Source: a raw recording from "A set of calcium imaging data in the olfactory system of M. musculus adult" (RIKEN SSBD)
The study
The collection is in vivo two-photon GCaMP imaging of the adult mouse olfactory system (sensory neurons, their axon terminals in glomeruli, and mitral/tufted cells). It compares activity during nasal airflow and during odors at several dilutions.

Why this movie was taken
It is one trial of a concentration series with acetophenone and guaiacol mixtures and a blank. A living, tracheotomized mouse received a mixture containing acetophenone, 1:900 (name and dilution inferred from the file label; proportions unknown). GCaMP3 reports calcium in mitral/tufted cells, inferred to be dendrites in glomeruli. Artificial sniffing ran at one cycle per 0.6 s (inferred). Odor onset, about 55 s, is inferred, not recorded; offset is not given. Both panels show the same 509 x 24 µm strip, 0.66 µm per displayed pixel. Top: fluorescence, gray, lightly smoothed. Bottom: dF/F against the 48-53 s mean, blurred by 4 µm: black no change, red +30%, yellow +80%, white +150% or more, blue -25%, cyan -50%. There are 207 frames, 0.106 s apart, each the mean of 3 scans, from 48.0 to 69.8 s of a 73 s recording. Motion and bleaching are uncorrected.

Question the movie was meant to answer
Does mitral/tufted calcium change along this strip around the time of odor delivery at this dilution, and if so where, when, in which direction and for how long?

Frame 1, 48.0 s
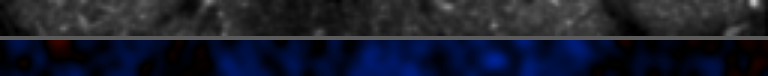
The strip crosses the tufts of mitral and tufted cells, the olfactory bulb's output neurons. Granular, GCaMP3-bright neuropil lies in patches separated by darker gaps, probably neighbouring glomeruli with periglomerular cell bodies or vessels between them. In the mouse, sensory neurons expressing the same odorant receptor converge on a glomerulus and release glutamate onto these tufts, while periglomerular and short-axon cells inhibit both the terminals and the tufts. GCaMP3 reports the net calcium entering the dendrites through receptors and voltage-gated channels, so it follows spikes only indirectly and with a lag. Airflow alone can drive the circuit, because sensory neurons are also mechanosensitive, so artificial sniffing may impose a rhythm before any odor arrives. The acetophenone-containing mixture will test which tufts are excited, which are suppressed, and for how long.

At this point, before the inferred odor onset, the network is at its baseline. Tuft calcium through the central and right-central neuropil sits modestly below its own 48-53 s mean, while the flanking regions stay nearer to it. Such a shared dip could be the trough of a sniff-coupled or spontaneous fluctuation; a slight focus shift could also produce it. One frame cannot separate these, and since it belongs to the reference period, it is not odor-evoked inhibition.

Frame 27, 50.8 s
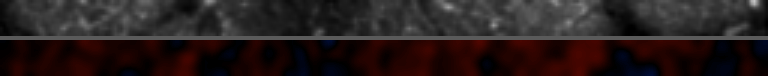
The tufts are idling without odor, and their calcium swings to a regular beat. Between 48.0 and 50.8 s most of the strip crests at about 48.3, 48.9, 49.5, 50.1 and 50.7 s, with sags between, so the dip at 48.0 s was simply one trough. Five crests 0.6 s apart match the inferred sniff cycle. In other mouse bulbs receptor neurons lock to odorless airflow, partly through mechanosensation [PMC7378796], so each artificial sniff probably releases a little glutamate onto the tufts.

The swing is small, about 4-6% either side of the mean, and its size depends on territory. The neuropil right of the left-central patch swings most, the left-central tufts miss some crests, and the rightmost patch moves by only about 2%. Separate glomeruli receiving different receptor input would give this pattern. Bright processes and dim neuropil within a territory change in nearly the same proportion, which favours calcium, although a small movement in depth cannot be excluded. An odor response will need to exceed this beat and persist.

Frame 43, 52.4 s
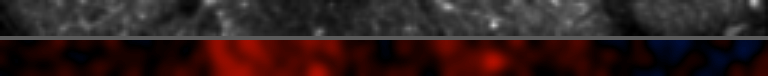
The tufts keep their pre-odor beat: most of the strip crests at 51.3, 51.9 and 52.4 s and sags at 51.1, 51.6 and 52.1 s, about 0.6 s apart. Airflow-paced receptor input remains the leading explanation. GCaMP3 does not forbid it: in cardiac cells its signal falls with a time of about 0.22-0.25 s [PMC4630588], fast enough to leave a small ripple at this rate. Breathing-linked movement at the same period could still add to it.

At 52.4 s the crest is larger and less even. The left-central tufts reach about +13% on average and almost +20% in places, a spot in the right-central patch rises too, while the far-left patch barely changes and the rightmost stays at its mean. Such a local surplus suggests that the left-central tufts received an extra burst of input on this sniff; in the no-odor trial of the same tissue they once reach about +19% in the same way. Nothing built up beforehand, so this is not yet a sustained response.

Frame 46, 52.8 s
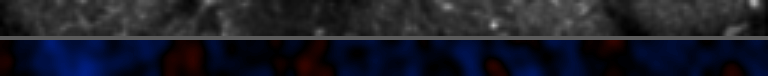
The tufts fall back to baseline, so the stronger upswing at 52.4 s was a single-sniff event and not the start of a response. The left-central neuropil fades stepwise over about 0.3 s, from +13% on average to near zero, while the other responsive patches sink to about 3-6% below their means as the next sniff trough arrives. The rightmost patch follows only weakly.

The graded fall fits a small calcium transient in the left-central tufts, cleared by pumps and exchangers after a brief burst of receptor input, riding on the shared sniff beat. Its speed is within what GCaMP3 can follow, so movement is not needed to explain it, though a small part cannot be ruled out. Trough to trough, from about 52.2 to 52.8 s, this swing lasts one sniff cycle like those before it. The low phase precedes the inferred odor onset and is not odor-evoked inhibition.

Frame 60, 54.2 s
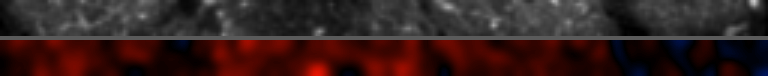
The tufts continue their pre-odor beat: calcium crests across most of the strip at about 53.1, 53.7 and 54.2 s and sags at 53.4 and 54.0 s, again one sniff cycle apart. The size stays near 5% either side of the mean, as expected if each airflow pulse delivers a small, fixed amount of receptor input.

The left-central tufts depart from this. They skip the 53.7 s crest and sink to about -9% by 53.9 s while both neighbouring regions rise, then join them at 54.2 s at about +11%. The rightmost patch stays near its mean both times. A missing crest in one territory is more easily explained by that glomerulus receiving less drive, or more periglomerular inhibition, on one sniff than by movement of the whole bulb, although uneven tilt through focus is possible. The hottest spot lies on a bright punctum, where a slight displacement would mimic calcium entry.

The latest upswing follows a trough directly and precedes the inferred odor onset, so only persistence would make it a response.

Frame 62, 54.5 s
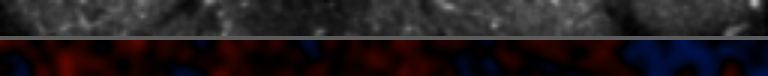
The tufts lose the 54.2 s upswing within about 0.3 s, so it fails the persistence test and belongs to the pre-odor sniff beat. Left-central neuropil holds about +9% at 54.3 s, then drops close to its mean by 54.5 s; the hot punctum fades first. Ending of the brief receptor input, with calcium extruded between sniffs, could produce this, and it leads straight into the next trough.

The rightmost patch behaves slightly differently: it slips to only about 3% below its mean, while its neighbours are still returning to baseline. Its tufts, across the dark gap, may belong to a separate glomerulus with weak airflow drive, and a dip this small is within its ordinary swing. It gives no evidence of lost input or of inhibition from periglomerular cells.

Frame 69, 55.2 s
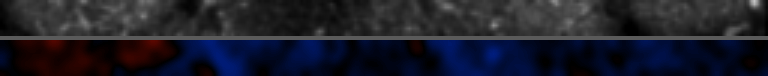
The tufts complete one more airflow cycle around the inferred odor onset, and none shows an odor response. After a shared sag at 54.6-54.7 s, the far-left patch and the right-hand central neuropil crest at about 54.9 s, near +8% and +12%, and fall again by 55.1-55.2 s. The timing and size match the beat of the preceding seven seconds, so receptor neurons are probably still responding to airflow alone.

The left-central tufts fail to join this crest, drifting to about -5 to -7% and staying there to 55.2 s, as they did at 53.7 s. Reduced airflow-driven input or some periglomerular inhibition could hold them down, but the dip is no deeper than earlier ones. At 55.2 s most of the strip is in its trough, with only the far-left patch still slightly raised. The rightmost patch remains within a few percent of its mean.

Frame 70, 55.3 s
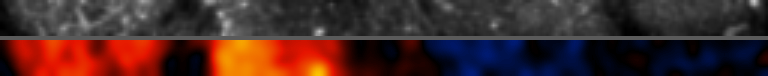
Tufts in two left-hand territories abruptly gain calcium, in the first rise to clearly exceed the sniff beat. Within about 0.1 s the far-left patch climbs from near baseline to about +27%, and the left-central neuropil jumps from slightly below its mean to about +45%, highest at a bright punctum. The dark gap between them stays near baseline, and the right-central and rightmost tufts remain weakly lowered.

The two rises probably have different triggers. In the no-odor trial the far-left tufts also burst at 55.2-55.4 s, to almost +60%, while the left-central tufts stay below +10%. The far-left burst therefore probably reports the switch of the delivery line itself, through a flow change sensed by receptor neurons or a trace odor in the line. The left-central rise is the better candidate for the odor mixture: receptor neurons feeding that glomerulus have begun releasing glutamate, opening NMDA receptors and voltage-gated calcium channels in the tufts. Its persistence is untested.

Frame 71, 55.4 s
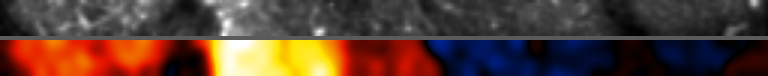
Tufts in the left-central territory are now strongly excited: their fluorescence doubles within about 0.2 s, from +45% at 55.3 s to about +105% on average. The neuropil brightens as a whole while its processes stay in place, and the no-odor trial shows nothing comparable there, so an odor response is the leading reading. The active territory is about 85-90 µm wide with steep edges, the size of a typical single glomerulus (median about 78 µm in young adult mice [PMC12686850]). Tufts sharing one receptor's glutamate input, probably reinforced by dendritic coupling and spikes, would rise together like this.

Other territories change less. The far-left tufts reach about +38%, and the neuropil just right of the hot territory rises to about +18%. Both also rise at this moment without odor, to almost +60% and +26%, so neither step needs the odor or light scattered from the hot neighbour. Beyond a sharp border the right-central tufts miss the crest of this sniff and stay about 6% low, where the no-odor trial shows a slight rise; brief lateral inhibition is possible, but the effect is small.

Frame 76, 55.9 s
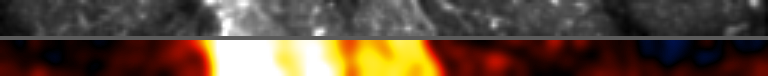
Tufts in the left-central territory now sustain their calcium rise: its left part exceeds +150%, the top of the measured range, from 55.5 s, and the rest stays around +80-150%. Outlasting half a second with structures in place, this passes the persistence test and strongly favours an odor response.

Tufts just to the right are recruited by the odor one sniff later. They hold near +25-30% from 55.5 to 55.7 s, a step that also occurs without odor, then climb to about +50% at 55.8 s and +83% at 55.9 s, about four times what the same sniff produces in the no-odor trial. The rise stops at a steep oblique border, so these tufts probably form a second glomerulus, reached once another sniff has raised the odor at the epithelium.

The far-left tufts return to baseline, losing about two-thirds of their signal every 0.23 s, just as they do without odor; the brief drive has ended and no inhibition is needed to explain it. The right-central tufts, low by 5-8% through the whole previous sniff, end that low at 55.9 s, so any inhibition was weak and brief.

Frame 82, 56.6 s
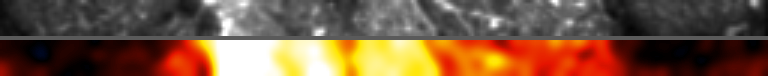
Tufts in the right-central patch now gain calcium, making this the third central territory recruited in sequence. They rose to about +16% at 56.0 s, fell back to near baseline by 56.4 s, then climbed over two frames to about +30-55%, highest at a punctum. The rise fills the patch but stops at the dark gap before the rightmost tufts, which stay near their mean. That confinement suggests glomerulus-specific receptor input. The dim tissue between the far-left and left-central territories joins on the same sniffs, to about +25% at 56.0 s and +33% now, with only weak and brief changes without odor.

New steps began at about 55.3, 55.8 and 56.5 s, matching the sniff period. Probably each inhalation raises odor at the epithelium, recruiting less sensitive receptors later, although slow relief from inhibition could also delay these tufts. The no-odor trial shows no such rise in the right-central patch, so the odor is the likely cause; persistence is untested.

The left-central tufts and their right-hand neighbour hold high, dipping slightly around 56.3-56.4 s between sniffs. Renewed glutamate release with each sniff probably sustains them, with calcium clearance and GCaMP3's slow decay smoothing the bursts.

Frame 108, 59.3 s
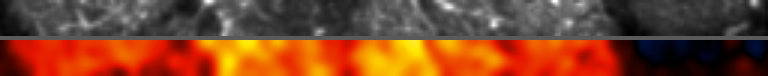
The tufts settle into an odor response that beats with every sniff. From 57 to 59.3 s each active territory rises and falls with a 0.6 s period: at the end of this stretch the left-central tufts swing between about +50% and +95%, their right-hand neighbour between +65% and +96%, and the right-central tufts, which now pass the persistence test, between +35% and +72%. The lower values at 59.3 s are such a trough, so they do not mean the odor has ended. The usual jitter in tissue position cannot produce swings this large.

Beneath the beat the territories differ. The left-central crests fall steadily from above +130% to about +95%, as receptor adaptation or inhibition of the terminals by periglomerular cells would cause; the neighbour's fall less, and the right-central crests level off near +70%.

The far-left tufts are active again from about 56.8 s, averaging near +30%, but crest 0.2-0.3 s after the central territories, nearly in antiphase, although all shared one phase before the odor. The odor has therefore probably changed when in the sniff their input arrives, or early inhibition delays them. Glutamate transients are known to vary in latency between glomeruli [PMC8059884]. The rightmost tufts stay at baseline.

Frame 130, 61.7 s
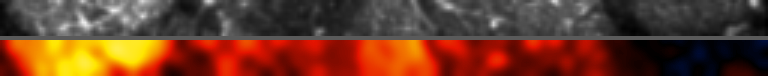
The tufts switch dominance as the central response shuts down. Until about 61.0 s the sniff beat continues, with left-central crests sliding from about +95% to +70%, the neighbour's from +95% to +87% and the right-central crests steady near +75%. The crest at 61.3 s is then cut short, and all three decline without another upswing, to about +23%, +44% and +18% by 61.7 s. A decay time of about 0.25-0.3 s is what GCaMP3 gives once calcium entry stops, so glutamate release onto these tufts has probably ended.

The far-left tufts do the opposite. Having crested between the central beats until 61.0 s, they jump from about +30% at 61.2 s to +70% at 61.7 s, filling their sharply bounded territory. In the no-odor trial these tufts burst at 61.2-61.4 s as well, six seconds after their first burst, so the delivery line probably switches back at about this time and they respond to that change. The burst is larger and later here, to which odor history, release from lateral inhibition or an offset response may add. The tissue does not shift visibly, so tilt is not needed. The rightmost tufts still do not respond.

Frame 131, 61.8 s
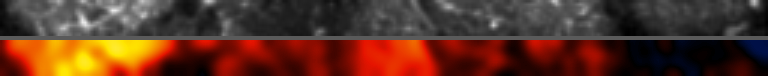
The central territories keep losing calcium, so the shutdown at 61.7 s continues without a new event. The left-central tufts slip to about +15%, their right-hand neighbour to about +34% and the right-central tufts to about +12%. Each loses roughly a quarter to a third of its remaining signal in 0.1 s, which is how calcium extrusion and GCaMP3 unbinding should look once receptor input stops. No sniff crest interrupts the fall, another sign that odor drive has been withdrawn.

The far-left tufts ease to about +60% within the same sharp border. In the no-odor trial their burst is almost over by now, below +10%, so something more than the line switch keeps them active. Longer receptor input after the odor is one possibility, and altered inhibition another. The rightmost tufts stay near baseline.

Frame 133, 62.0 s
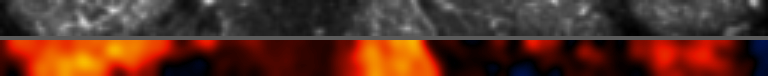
Tufts in the rightmost patch, silent throughout the odor response, now gain calcium. They go from baseline to about +9% at 61.9 s and +20% at 62.0 s, reaching +30% in places, filling the patch but not the dark gap beside it. This is several times their ordinary swing. The 1:2700 acetophenone trial shows a weaker rise here at the same stage and the no-odor trial does not, which favours glomerulus-specific input arriving late, or release from lateral inhibition as the centre quiets.

The left-central tufts' right-hand neighbour reverses its decline, from about +34% to +52% within its oblique border, about one sniff after its last crest, so another sniff probably renewed its receptor input. The left-central tufts do not follow: they slip to about +7%. The right-central tufts return to about +3 to +7%, with small raised spots. Drive to the two adjoining central territories therefore differs on this sniff, through different receptor sensitivity, adaptation or inhibition.

The far-left tufts ease to roughly +45%, with calcium probably being extruded as their burst wanes.

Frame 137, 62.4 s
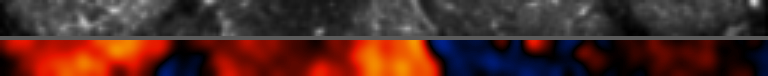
The rightmost tufts lose most of their late calcium gain. It peaks near +20% at 62.1 s and falls within about 0.2 s to +7-9%. This was a brief burst and not a sustained response; its decay, about 0.25 s, matches that of the odor response elsewhere, as expected for one sniff's receptor input followed by extrusion.

The two adjoining central territories keep different levels. The right-hand neighbour crests near +58% at 62.1 s, dips to +40% at 62.3 s and partly recovers, still following the sniff. The left-central tufts slip to just below baseline by 62.3 s, then rise within one frame to about +14%. The upturn comes with the next sniff, so receptor input to these tufts may be returning, but one frame this small does not yet exceed the earlier flicker by much.

The far-left tufts held near +49% at 62.1-62.2 s before easing to about +33%, so their burst wanes in steps. The right-central tufts sink slightly below their mean; post-response inhibition is possible, but bleaching or drift could do this.

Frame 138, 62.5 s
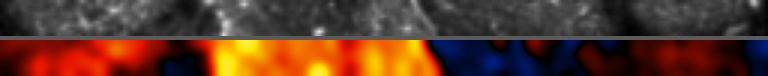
The left-central tufts fire a second abrupt burst: within about 0.1 s their calcium jumps from about +14% to +60%, reaching +80-90% near the left edge and at a bright punctum. Dim neuropil and bright processes brighten together without obvious displacement, filling the sharply bounded territory that led the first response. Renewed glutamate release onto tufts sharing receptor input explains this better than movement, though persistence is untested.

The burst comes about 0.5-0.6 s after the right-hand neighbour's upswing at 62.0 s, so another sniff may have triggered it, and about 1.3 s after the delivery line probably switched back. The same tufts reignite after the first response in the 1:2700 acetophenone and 1:8100 guaiacol trials but not in the no-odor trial, so the burst depends on the preceding odor. Relief from inhibition, a rebound at offset, or receptors responding again as lingering odor thins could each do this.

The neighbour rises modestly, to about +60%, while the far-left tufts ease to about +25%. That opposition allows lateral inhibition, but their decline had already begun. The right-central and rightmost tufts are essentially unchanged, so the new drive is glomerulus-specific.

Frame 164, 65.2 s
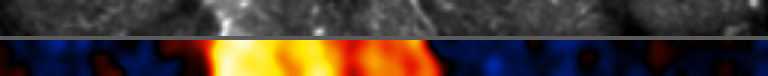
The left-central tufts turn their second burst into a sustained response that beats with each sniff. Their calcium climbs over three sniffs, with crests of about +81%, +109% and +116%, to a steady swing between about +80% and +120%, above +150% near the left edge. Each inhalation is therefore probably renewing glutamate release onto them.

The adjoining neighbour behaves quite differently. Its signal sinks smoothly from about +65% at 63 s to +47%, with scarcely 1% of sniff ripple, although it had swung by 15% either side during the first response. Movement large enough to shake the left-central signal would shake this one too, so movement cannot explain the beat. The neighbour is probably held by tonic input or slowly cleared calcium no longer paced by airflow. A less active seam separates the two territories, consistent with different receptor inputs.

The far-left tufts decline to baseline by 64.2 s. Their fall takes about 0.8 s per e-fold, more than three times slower than after their first burst, so their drive tapers off gradually. The rightmost tufts return to baseline; the right-central tufts stay marginally low, which bleaching could explain.

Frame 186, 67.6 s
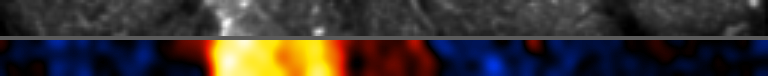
The two adjoining central territories separate almost fully: the left-central tufts keep their second response going while their right-hand neighbour nearly falls silent. The neighbour's calcium drops from about +47% at 65.2 s to +33% at 66.4 s and +20% at 66.8 s, pauses, then sinks to +9%, with a slightly higher remnant along its oblique border. This takes over two seconds, far slower than the 0.25-0.3 s decay seen when the first response stopped, so tonic receptor input is probably tapering, or periglomerular inhibition growing, while the tufts extrude calcium.

The left-central tufts go on swinging with every sniff, between about +72-83% and +108-119%, with crests above +150% near their outer edge. The crests barely weaken over these two and a half seconds, so little adaptation shows. The dips at 66.0 and 67.2 s are troughs of this beat. Far-left tufts swing by only about 3% at the same period and the neighbour by about 2%, so shared movement is too small to account for it; separate receptor inputs explain the split better.

The far-left and right-central tufts stay 5-10% low and the rightmost near baseline.

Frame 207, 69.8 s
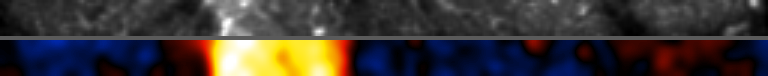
The left-central tufts are still strongly active when the movie ends, more than seven seconds into their second response, so its full duration remains unknown. Their calcium swings between about +65% and +108% with each sniff, again exceeding +150% near the outer edge at 69.8 s; the low at 68.3 s is one trough of this beat. Crests have weakened only slightly from about +119% at 65 s. GCaMP3 decay alone could not hold this level, so glutamate release probably continues sniff by sniff, driven by lingering odor or a sustained offset response.

Their right-hand neighbour completes its decline, from about +9% to just below baseline by 69.3 s, the level it also reaches late in the no-odor trial. Its tufts have probably lost their tonic input, though lateral inhibition from the active territory remains possible.

The rightmost tufts hover between about -3% and +7%, within their usual flicker. The far-left low of about 8% is matched without odor, so bleaching or drift is enough to explain it. The right-central low, about 7% where the no-odor trial shows about 1%, could include slight suppression after the odor, but it is very small.

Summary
Olfactory sensory neurons release glutamate onto mitral/tufted dendrites within glomeruli, while local interneurons shape that input. GCaMP3 reports the resulting dendritic calcium. From 48 to about 55.2 s the tufts swung by roughly 5% with a regular 0.6 s period, probably airflow-driven, with some movement possible. At 55.3 s the left-central tufts burst, exceeding +150% in part by 55.5 s. Their right-hand neighbour followed strongly at 55.8-55.9 s and the right-central patch at about 56.5 s, suggesting that separate glomeruli were recruited on successive sniffs. Until about 61.3 s every responding territory beat with the sniff; the left-central crests weakened, while the far-left tufts beat nearly in antiphase. The central response then stopped, and the far-left tufts gave their largest rise at 61.3-61.7 s. The left-central tufts burst again at 62.5 s and beat with each sniff to 69.8 s, beside a neighbour whose calcium declined smoothly, without a beat, to baseline by about 69 s. Changing receptor input and inhibition probably both contributed, but calcium alone cannot separate them.

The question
Largely answered for calcium. Calcium rises, by territory: left-central from 55.3 s (above +150%, quiet at 61.8-62.4 s, active again from 62.5 s to the end), its neighbour from 55.8 s to about 67-69 s, and right-central from 56.5 s to about 61.8 s. The dim tissue left of the left-central tufts also responds, from about 56.0 to 61.7 s. Compare the frames at 54.5, 56.6 and 69.8 s. The no-odor trial lacks all these strong central responses. It does contain far-left bursts at 55.3 s (+59%) and 61.3 s (+45%) and small steps in the neighbour, so those moments probably mark the delivery line switching, and the far-left bursts at both times are not simply odor responses. The far-left activity between them (about +25%) and its long tail to 64 s do require odor. The rightmost tufts rise only briefly, to about +20% at 62.0 s. Suppression is slight at most: the right-central tufts run 5-8% low for one sniff at 55.3-55.8 s and again late. Stimulus times are unrecorded and this is one trial at this dilution.

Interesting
1. The left-central tufts respond twice, separated by near-baseline calcium, and the second phase is locked to the sniff. It recurs with 1:2700 acetophenone and 1:8100 guaiacol mixtures but not without odor. With 1:300 guaiacol these tufts instead go quiet during the odor and stay so. A sensitive glomerulus that adapts at high concentration and responds again as lingering odor thins would fit; true offset responses occur but are rare in the glomerular layer (2% of responding glomerular regions in one study [PMC3578271]). Varying odor duration while recording odor in the nose and receptor-terminal calcium would decide.

2. Adjoining central territories share the first response, then diverge in level and in kind: after 63 s the left-central tufts swing by 20% with each sniff while the neighbour carries a smooth, tonic signal with about 1% ripple. Movement cannot do this. Separate receptor inputs are likely, with lateral inhibition possible. Presenting acetophenone and guaiacol singly, imaging terminals, and blocking GABA receptors locally would distinguish these.

3. Odor changes sniff timing. The far-left tufts beat in phase with the others before odor, and 0.2-0.3 s later than the central territories during it; three other odor trials show lags of 0.15-0.24 s against the same neighbour, the no-odor trial 0.03 s. Phase could therefore carry odor information beside amplitude. Later receptor drive or early inhibition could cause the shift. Changing sniff rate and dilution while imaging receptor terminals would show which.

